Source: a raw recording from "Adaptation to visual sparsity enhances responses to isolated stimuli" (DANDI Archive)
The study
The authors image genetically targeted neurons of the motion-vision pathways in the optic lobe of living, head-fixed Drosophila by two-photon microscopy while the fly views light and dark patterns. They ask whether and how responses depend on stimulus sparsity, that is, whether contrast changes are rare and isolated or dense.

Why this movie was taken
It is one of many recordings covering several cell types. Here L3 lamina neurons, postsynaptic to photoreceptors, express GCaMP6f (brighter = more calcium) in a female, 2-7 days old (listed genotype +;UASGC6f_+;0595_+). One optical plane, excitation 930 nm. Top: fluorescence. Bottom: difference from each pixel's median in this clip (grey none, white brighter, black dimmer). The clip is the first minute of 15 min, 0 to 59.69 s, 195 frames, each averaging 4 raw frames (about 0.31 s at the stated 13 frames/s; the file also carries a conflicting rate of 3). Background was subtracted and the image smoothed; fast changes are blurred. Stimulus identity and times, scale and orientation are not recorded. Speckle is photon noise; paired black and white edges may be tissue motion, faint stripes stray stimulus light. Nobody chose it for what it shows, and it may be uneventful.

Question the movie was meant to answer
Does calcium in L3 neurons change during the recording, when, where in the field, and do different parts change together or separately?

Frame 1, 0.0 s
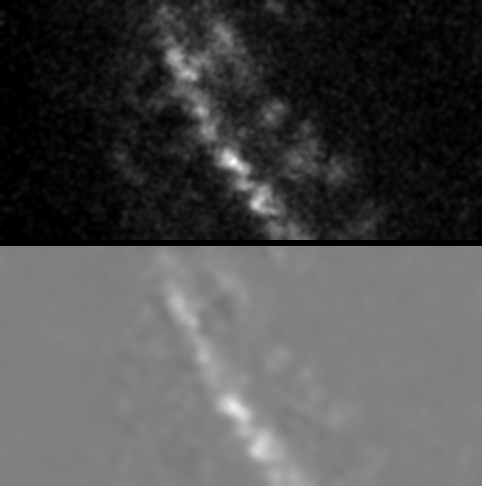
L3 neurons carry luminance information from the photoreceptors to the medulla, one cell per visual column. From other work, light makes photoreceptors release histamine, which opens chloride channels and hyperpolarizes L3. Dimming lifts that inhibition, so L3 depolarizes, calcium enters its terminals and transmitter release rises. L3 also holds a sustained response that reports how dark its patch of the scene is. The terminals normally end in medulla layer M3, so the beaded diagonal row here is probably a series of neighbouring column terminals cut in one plane. The fainter patches beside it could be L3 axons or other labelled processes, which one plane cannot settle. The experiment asks whether rare, isolated contrast changes drive these cells differently from dense ones.

The terminals start with calcium apparently above their typical level for this minute: GCaMP6f is brighter than the clip median along the whole row, most strongly in two clusters of terminals, while the side patches rise only weakly. A shared elevation would fit a dark or dim start that leaves L3 released from inhibition, but no stimulus time is recorded. Early bleaching or a focus shift could also contribute, so how fast the row falls, and whether it recovers, will be informative.

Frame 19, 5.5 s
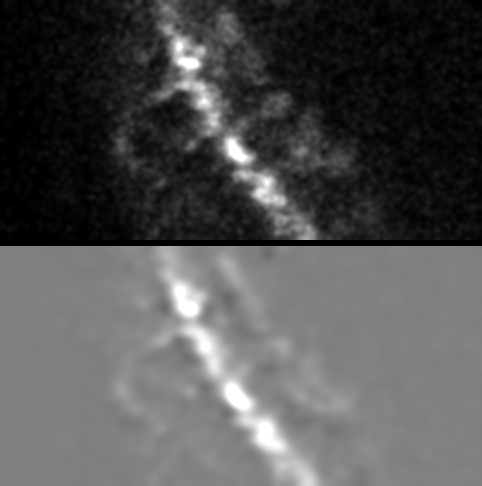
The L3 terminals gain calcium over the first second, hold it, then lose and regain it within about a second. GCaMP6f along the row climbs by about a third to 1.2 s, sags slightly, drops by roughly a quarter between 4.0 and 4.9 s, and by 5.5 s exceeds every earlier level. The upper terminals dip less and slightly later, so the response is shared but uneven in size.

Stray light in the cell-free background appears at 4.0 s, lasts to 4.9 s and is gone at 5.2 s, so the screen probably brightened for about a second just as calcium fell. The likely chain is that light made photoreceptors release histamine, which hyperpolarized L3 and cut calcium entry; when the light went, L3 depolarized again and its calcium channels reopened. The opening rise comes in darkness and could follow the screen going dark at the start, which is a guess.

The neighbouring patches change far less than the row, which argues against a focus or laser change as the main cause, and the recovery rules out bleaching. A thin process joining the row is also clearer at 5.5 s, either from calcium rising in it or from a small tissue shift.

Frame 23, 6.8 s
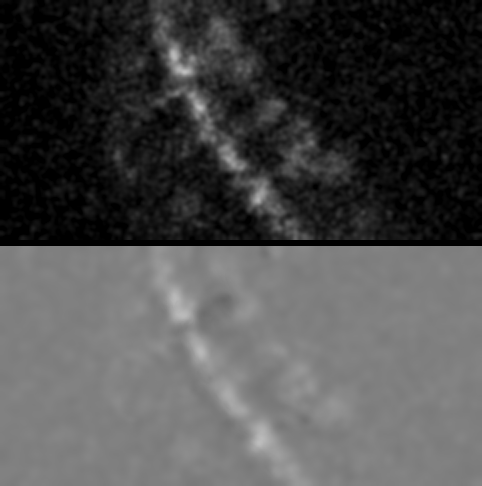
The L3 terminals lose calcium a second time, again along the whole row. GCaMP6f eases from its 5.5 s peak to 6.2 s, then drops to about half that peak by 6.8 s. The fall is similar along most of the row, while the uppermost terminals again keep somewhat more. The row still sits above its median for the minute, so calcium may have further to fall.

Stray stimulus light returns to the background at 6.2 s, just as the fall begins, as it did at the previous dip. A second bright flash therefore probably triggered histamine release, hyperpolarized L3 and stopped calcium entry, with pumps and buffers clearing what remained and GCaMP6f's own decay limiting what we see. The tissue shifts slightly by 6.8 s, but the side patches change little, so focus loss is unlikely to be the main cause.

The thin process dims with the row, which modestly favours a calcium change in it over movement alone.

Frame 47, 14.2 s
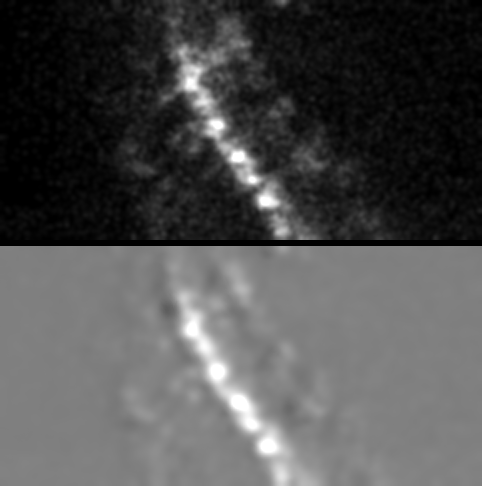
The L3 terminals cycle together between high and low calcium with a steady rhythm of about 2.1 s. GCaMP6f along the row bottoms at 7.1 s, peaks at 7.7 s, bottoms at 8.9 s, peaks near 10 s, bottoms at 11.1 s, peaks at 11.7 s, bottoms at 13.2 s and is high again from 13.5 to 14.2 s. Over most of the row these changes coincide within a small fraction of a frame; only the uppermost terminals swing less and less regularly. Differences in peak size between beads, probably single-column terminals, may reflect local drive, indicator level or how the plane cuts them.

The rhythm is in antiphase with the stray light in the background, which appears for about a second, vanishes for about a second and repeats. The terminals therefore almost certainly follow a flickering light over many columns: each bright phase makes histamine that shuts calcium entry, and each dark phase releases L3 and lets calcium back in. So regular a match makes spontaneous shared activity unlikely as the cause.

The tissue also shifts with the cycles, yet the side patches change by only about a tenth while the row changes about twofold, so motion cannot explain the swings. The thin process again brightens and dims with the row, strengthening the case for calcium changes in it.

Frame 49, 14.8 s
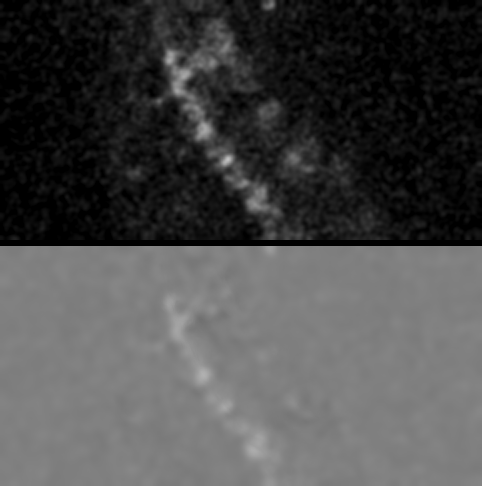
The L3 terminals shed half their calcium along the whole row in about 0.6 s, ending the high phase seen at 14.2 s. GCaMP6f drops steeply by 14.5 s and further by 14.8 s, when the row is only modestly above its median. Along the row, terminals lose a similar share in the first step, about a fifth to a third, so those that look brightest at 14.5 s had mostly started higher rather than clearing calcium later.

Stray stimulus light returns to the background at 14.5 s, in the same frame as the first drop. Renewed light over many columns therefore probably restarted histamine release, hyperpolarized L3 and closed its calcium channels, with extrusion and buffering doing the rest. The side patches stay visible while the row collapses, so the sideways tissue shift cannot account for the loss. Transmitter release onto medulla partners would be expected to drop as well, which this movie does not measure.

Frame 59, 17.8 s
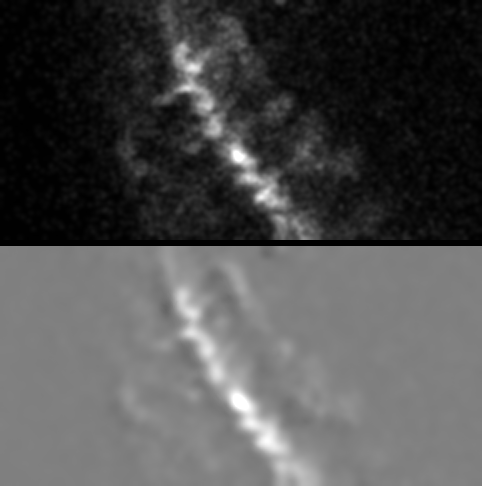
The L3 terminals go through one full calcium cycle and begin another in three seconds, still as one population. GCaMP6f reaches its trough at 15.1 s, is already recovering at 15.4 s, is high from 15.7 to 16.3 s, and by 17.2 s has dropped slightly below its median. By 17.8 s it is strongly high again, most of all in the mid-row and lower terminals.

The stray light in the background is gone by 15.7 s, returns at 16.3 s and is gone again at 17.5 s, so each rise follows darkening and each fall follows light, as in the cycles before. Calcium channels probably open promptly as histamine release stops and L3 depolarizes, and close again when the light returns. Troughs have become deeper from one bright phase to the next, so a second of light does not by itself bring calcium to a fixed floor; progressive adaptation or a slow change of plane could cause this. Uneven peaks again fit differences in drive, indicator level or sectioning.

The tissue sits slightly displaced in the bright phases of the row, so a changed plane may add to the amplitude. Side patches persist through the 17.2 s trough, however, so movement alone is unlikely to explain the near-disappearance of the row.

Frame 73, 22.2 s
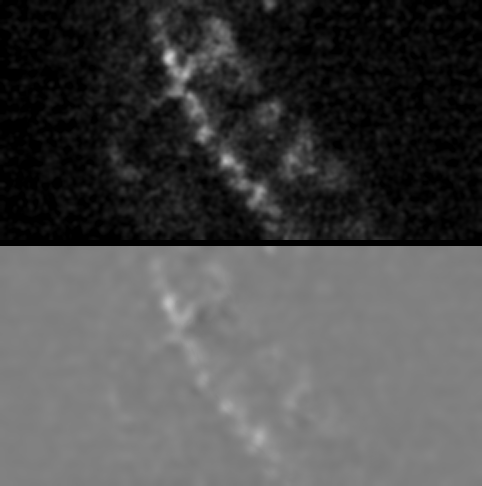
The L3 terminals hold high calcium for more than three seconds, the longest high phase since the opening one, then lose much of it together. GCaMP6f stays strong along the row in every frame from 17.8 to 21.2 s, with a shallow sag near 19.5 s, starts down at 21.5 s and by 22.2 s is only modestly above its median. The mid-row and lower terminals lose most; the upper ones keep relatively more.

The background carries no stray light through this plateau. Light returns at 21.5 s, with faint striping, in the same frame as the first clear loss. L3 therefore probably stayed depolarized while its columns were dark, with calcium entry keeping pace with extrusion, and histamine release then closed calcium channels when the screen brightened. A plateau with so little decay fits the sustained response of L3 terminals to dark steps known from other work (PMC8967382).

The tissue shifts sideways as the row dims, yet the side patches remain clear, so focus loss is unlikely to be the main cause.

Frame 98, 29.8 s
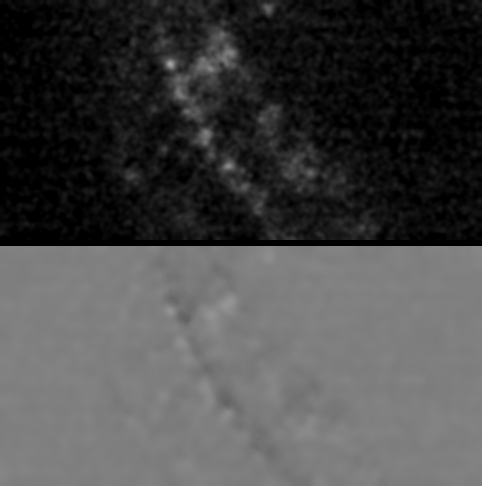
The L3 terminals settle to low calcium under steady light, then a brief rise travels along the row. GCaMP6f sinks from 22.2 s to slightly below its median by 25 s with no rise in any frame. At 27.1 s the upper terminals brighten first; by 27.4 s nearly the whole row is high, and at 27.7 s the upper end is falling while the lowest terminals peak. The lag from top to bottom is about 0.4 s, unlike the near-simultaneous earlier cycles. The row is back below median by 28.6 s.

Stray light stays in the background throughout, so this rise did not need the whole screen to darken. A dark edge or bar passing over neighbouring columns in turn would fit: each loses its photoreceptors' histamine briefly, L3 depolarizes, calcium enters, and the light then shuts it off again. That the object moved is an inference from the order of terminals.

The earlier decline had a quick part, within about a second of the light's return, and a slower part over about three seconds. With the light constant, the slow part may reflect calcium or L3 voltage settling gradually; bleaching or a slow change of plane could contribute. Paired edges at 29.8 s indicate a tissue shift, so small differences between beads there are not reliable evidence of separate activity.

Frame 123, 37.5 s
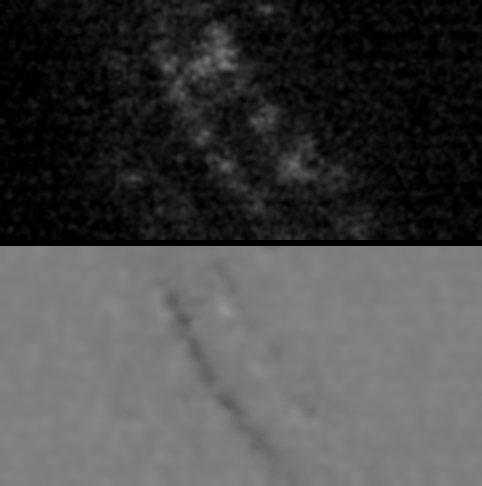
The L3 terminals stay at low calcium, with no shared or local rise in any frame from 29.8 to 37.5 s, the longest quiet stretch so far. GCaMP6f also sinks slowly, ending about a quarter lower, with nearly the whole row below its median and individual beads hard to pick out.

Stray stimulus light is present in the background throughout, so the columns were probably looking at a steadily lit screen with nothing dark crossing them. Steady histamine would keep L3 hyperpolarized and its calcium channels mostly closed while extrusion brings calcium to a lower resting level. The quiet stretch itself shows that the terminals do not cycle on their own at this light level.

Paired edges through much of this stretch show tissue shifts. At 37.5 s, however, the row's loss has little bright counterpart, while the side patches remain about as sharp as before, so a real calcium decline is likely. Bleaching or a small change of plane may contribute slightly.

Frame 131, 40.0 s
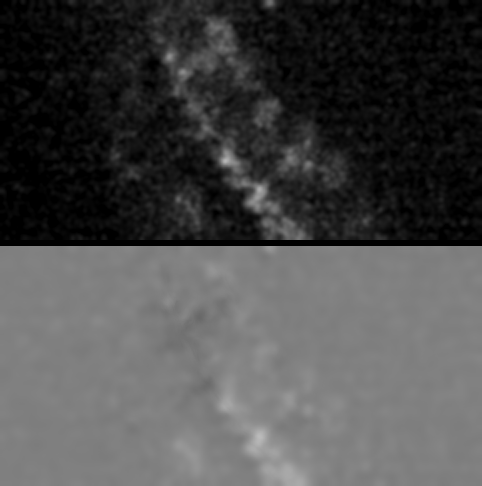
The lower L3 terminals regain calcium ahead of the upper ones, ending the quiet stretch. GCaMP6f is lowest near 37.8 s and stays below median along the row through 39.1 s. It creeps up by 39.7 s, slightly at the upper end, with the thin process faintly visible again. At 40.0 s the lowest terminals have reached three to four times their quiet level and the mid-row has begun to rise, while the upper ones stay near theirs.

The stray light in the background does not change, so this is not a darkening of the whole screen. A dark edge or patch reaching the lower columns first would release their L3 cells from histamine before their neighbours, letting calcium enter locally, in the opposite order to the rise at 27.4 s. What crossed the columns is a guess, but the order of the terminals is visible.

The whole field also shifts between 39.1 and 40.0 s, and a patch beside the lower row appears at 40.0 s, so movement may exaggerate the difference. The side patches gain much less than the lower terminals, so a real calcium rise there is very likely.

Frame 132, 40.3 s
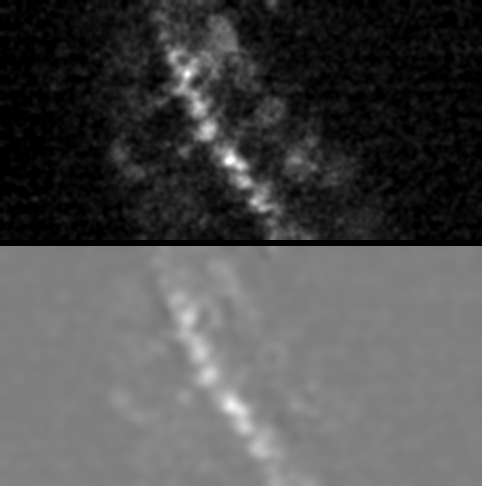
The calcium rise moves up the row: the upper L3 terminals join within about 0.3 s, while the lowest ones are already losing calcium. GCaMP6f climbs steeply in the mid-row and upper beads, which separate clearly again, the lowest end dims, and the very top of the row is only starting to brighten. This order continues what began in the lower terminals at 40.0 s, so a rise travelling from column to column describes it better than one shared step.

The background still carries stray light, so the screen as a whole was not dark. A dark object sweeping across the columns' fields of view is the likeliest cause: photoreceptors under it stop releasing histamine, L3 depolarizes and calcium channels open, and the reverse follows once it has passed. Its direction along the row would be opposite to that at 27.4 s.

The patch that appeared beside the lower row at 40.0 s has gone and the side patches have changed shape, so a small shift of plane may alter individual beads. The side patches gain little, so calcium entry probably accounts for most of the jump.

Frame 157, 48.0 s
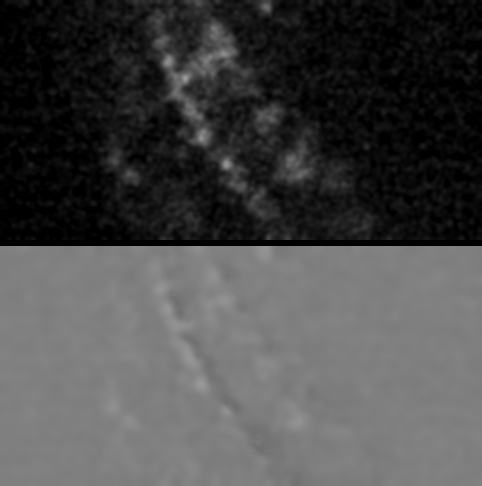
The L3 terminals finish one travelling calcium rise and, after six quiet seconds, produce another. GCaMP6f peaks last at the upper end, at 40.6 s, and the whole row is below its median by 41.5 s, then declines slowly to 46.5 s. The lowest terminals brighten at 46.8 s, the mid-row peaks at 47.1 s, the upper row at 47.4 s and the very top at 47.7 s, while the lower terminals are already dimming. At 47.4 s the row averages more than twice its quiet level; by 48.0 s it is falling everywhere.

Stray light stays in the background the whole time, so these are brief local responses within a lit scene. A dark edge or bar passing over neighbouring columns from the lower to the upper terminals would fit, releasing each L3 cell from histamine in turn and then shutting off its calcium entry again. The passage takes about 0.9 s here, longer than at 40 s, which may mean a different angle or speed; that is a guess.

The tissue hardly moves between 46 and 47.7 s and the side patches change little beside the row, so a shift of plane cannot explain the ordered rise. A patch beside the lower row at 46.8 s, also seen at 40.0 s, may be a labelled process responding with those columns.

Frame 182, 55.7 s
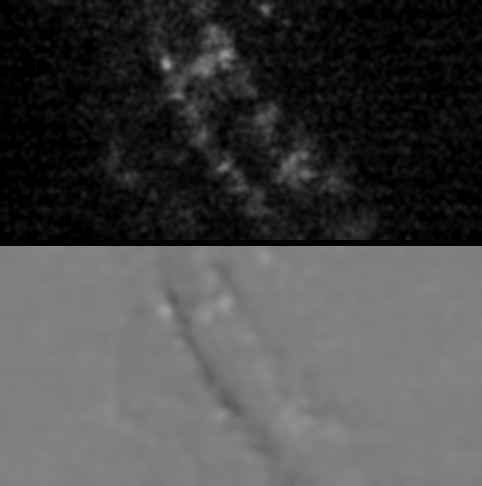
The L3 terminals return to low calcium after the rise at 47.4 s and stay there. GCaMP6f along the row reaches a low level by 48.3 s, holds just under its median to about 51 s, then sinks a further quarter or so by 53.2 s, with the beads dim and blurred, and remains there to 55.7 s. No frame in this stretch shows a shared or travelling rise.

Stray stimulus light is present throughout, so steady illumination, with histamine holding L3 hyperpolarized, is the likely reason. The terminals behave as in the quiet stretch after 29.8 s, which supports the view that they wait at low calcium until something dark reaches their columns.

One upper bead is bright at 49.2 s and again at 55.7 s, but it sits beside a dark edge, so a sideways shift of the row could explain it without separate activity. The side patches hold up much better than the row over the stretch, so bleaching or focus loss across the whole field is unlikely to be the main cause, although a small change of plane may contribute. They may belong to parts of L3, or other processes, whose calcium swings less.

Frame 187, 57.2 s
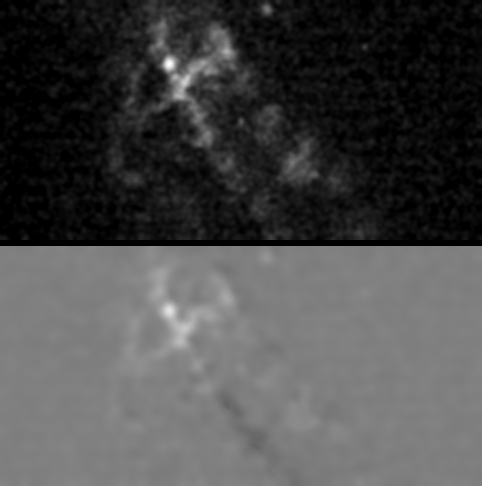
Calcium jumps in the upper part of the row within about 0.3 s while the lower L3 terminals stay low. GCaMP6f remains mostly below median along the row to 56.9 s. At 57.2 s the upper beads, the junction below them and the thin process joining there brighten to about twice their quiet level, the mid-row gains slightly, and the lower row does not change.

The background still carries stray light, so the screen as a whole has not darkened. A dark edge or bar that reaches the upper columns first would explain the pattern: their photoreceptors stop releasing histamine and their L3 cells depolarize before their neighbours'. The same upper-first order was seen at 27.1 s, and the reverse order at 40.0 and 47.1 s, so terminals along this row can clearly be driven at different moments.

Faint branches beyond the junction make a branched shape across the row. The same junction and branches are visible at 47.4 s, so they are probably a regular part of the labelled tissue, brightening with the upper terminals, rather than a separate neuron firing. A small plane shift may add to their clarity, but would not spare the lower row so selectively.

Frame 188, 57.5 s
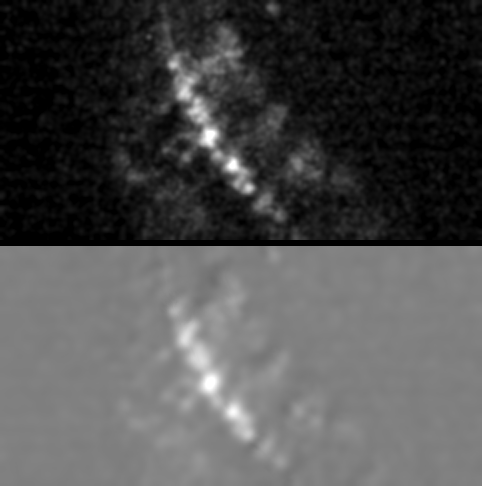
The calcium rise travels on down the row: mid-row L3 terminals now peak, the lower ones have begun to rise, and the uppermost are already past their maximum. GCaMP6f is strongest in two mid-row beads, which are sharp again, while the lowest end has gained only a little. Terminals at the two ends of the row are therefore at different phases of the same brief response.

With stray light unchanged in the background, the likeliest cause is a dark edge or bar moving across the columns, releasing L3 cells from histamine one after another so that calcium channels open in sequence. Alternative explanations are weaker: a depth shift would not be expected to pass along the row in order, and spontaneous shared activity would not either.

The branched shape at 57.2 s fades as the upper terminals dim, as expected if it brightened with them, although a small tissue shift in this frame may contribute to how completely it disappears.

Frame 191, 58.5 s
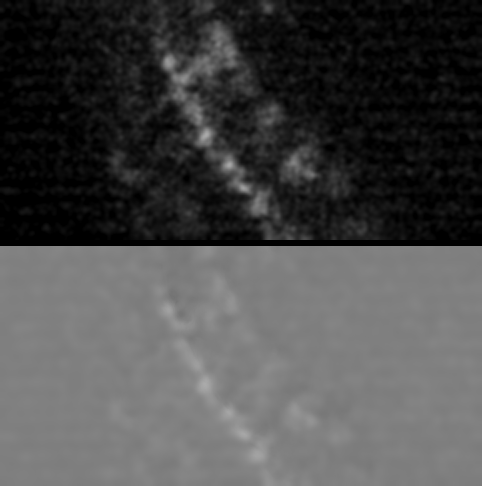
The calcium rise reaches the lowest L3 terminals and then dies away along the whole row. At 57.8 s GCaMP6f peaks in the lower terminals while the upper and mid-row beads have already dimmed; by 58.5 s the row is only modestly above its median. Counting from 57.2 s, the response has taken about 0.7 s to run from the upper end to the lower.

Stray light is present in the background at 58.5 s, as it has been throughout this rise, so the loss probably follows the passing of a dark edge or bar rather than the whole screen brightening again. Once the lit scene is back over each column, histamine release would resume, L3 hyperpolarize and calcium channels close, with extrusion clearing the rest.

The beads stay distinct and the side patches hold, so falling calcium explains the decline better than focus loss. The ordered passage through upper, middle and lower terminals makes separate timing along the row the simplest reading, even though the tissue also moves slightly.

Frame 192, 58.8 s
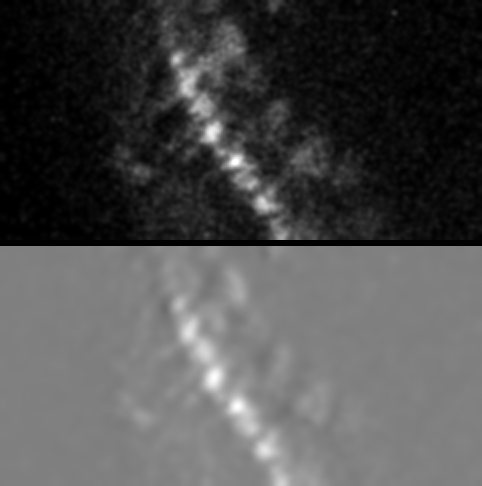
Calcium surges back into the L3 terminals along the whole row within about 0.3 s. GCaMP6f rises most in the mid-row and lower beads and clearly at the junction below the uppermost bead, which itself gains less. This time lower and upper terminals rise in the same frame, unlike the travelling rise that has just passed, so the row has returned to the synchronous kind of response.

The stray light that filled the background until 58.5 s, striping included, disappears in the same frame. That is the condition in which the row was high in the first 21 s, so the whole screen probably went dark: histamine release stops over many columns together, L3 depolarizes and calcium channels open. A lag of a fraction of a frame between terminals could not be seen.

The whole field also shifts sideways in this frame and the beads look crisper, so refocusing may add to the jump. The side patches move with the row but change little in brightness, so calcium entry probably dominates.

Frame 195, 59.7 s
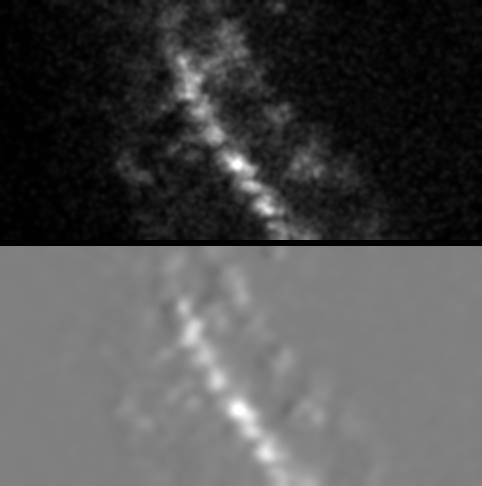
The L3 terminals hold high calcium to the end of the clip, so this rise already outlasts the peak at 57.5 s. GCaMP6f stays well above median along the whole row from 58.8 to 59.7 s, peaking at 59.1 s and sagging slightly. The background stays free of stray light, so continued calcium entry in a dark scene is the likely reason, with L3 depolarized and histamine release low. The level is close to that of the dark plateau near 18 to 21 s, so little signal was lost to bleaching over the minute.

The terminals do not hold equally. One bright mid-row bead dims over the last two frames and the upper beads soften slightly, while the next bead down and the lower terminals keep their level. Local differences in drive could do this, but bead shapes and the side patches also change, so a small plane shift is at least as likely.

Over the minute, L3 calcium changes in two ways: together along the row when the light over the whole field changes, and in sequence along it during the brief rises within the lit period. The exact pattern on the screen is not recorded, so what moved across the columns remains an inference.

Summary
L3 neurons carry luminance signals from photoreceptors to the medulla, one cell per column. From other work, light-driven histamine release hyperpolarizes L3, while dimming lets it depolarize, admit calcium at its terminals and release more transmitter; the response to darkness is sustained (PMC8967382).

Here the row of probable terminals is high in calcium when the background carries no stray stimulus light and falls when light appears. Calcium rose to 1.2 s and stayed high to 4.0 s, then cycled with a period of about 2.1 s until 17.5 s, in antiphase with light that came and went about once a second. It stayed high in darkness from 17.8 to 21.2 s, fell when light returned at 21.5 s, and remained low under steady light except for four brief rises near 27.4, 40.3, 47.4 and 57.5 s. When the light disappeared at 58.8 s the whole row rose and stayed high to the end. Flicker over many columns, followed by a lit scene crossed by a few dark edges or bars, would fit.

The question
Yes: calcium changes, strongly and repeatedly. It roughly doubles between light and dark phases of the flicker along the row, while the side patches change by about a tenth. Parts change together or separately depending on the moment. With the flicker, and at 21.5 and 58.8 s, most of the row changes in step within the resolution of a frame, although the uppermost terminals swing less. In the four brief rises the terminals peak in order over about 0.4 to 0.9 s: upper to lower at 27.4 and 57.5 s, lower to upper at 40.3 and 47.4 s. The rise at 47.4 s came with almost no tissue shift. Another fly's L3 recording shows the same light schedule, with brief rises at nearly the same times and in the same order along its row, so the stimulus very probably drives them. The light schedule is read from stray light and the pattern itself is not recorded, so the effect of sparsity cannot be measured from this minute alone.

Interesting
The same terminals answer synchronously to a change of overall light but one after another to something inside a lit scene. Confidence is high in the order, moderate that a moving dark edge or bar causes it. Mapping each terminal's receptive field with small flashes and then moving a bar at known speeds would test this.

Calcium falls quickly in the first second after light returns at 21.5 s, then more slowly to about 25 s, and flicker troughs deepen from cycle to cycle. Slow settling of L3 voltage or calcium under light could explain both, but the side patches also drift downward, so a slow change of plane contributes some of it. Confidence is moderate. Longer light steps with a calcium-insensitive reference, and voltage imaging, would separate these.

The terminal row swings strongly while the side patches barely change. If the patches belong to L3, calcium entry may be concentrated at release sites; they could instead be other cells. Confidence is high in the difference, low in its explanation. Single-cell labelling and volume imaging, with calcium channel knockdown in L3, would help.

The whole field often sits shifted to the same side when the row is bright, for instance at 58.8 s. The fly may move when the light changes, or image alignment may be pulled by the bright row. Either could alter swing size, but not produce opposite orders along the row. A red reference marker and simultaneous behaviour recording would separate these.

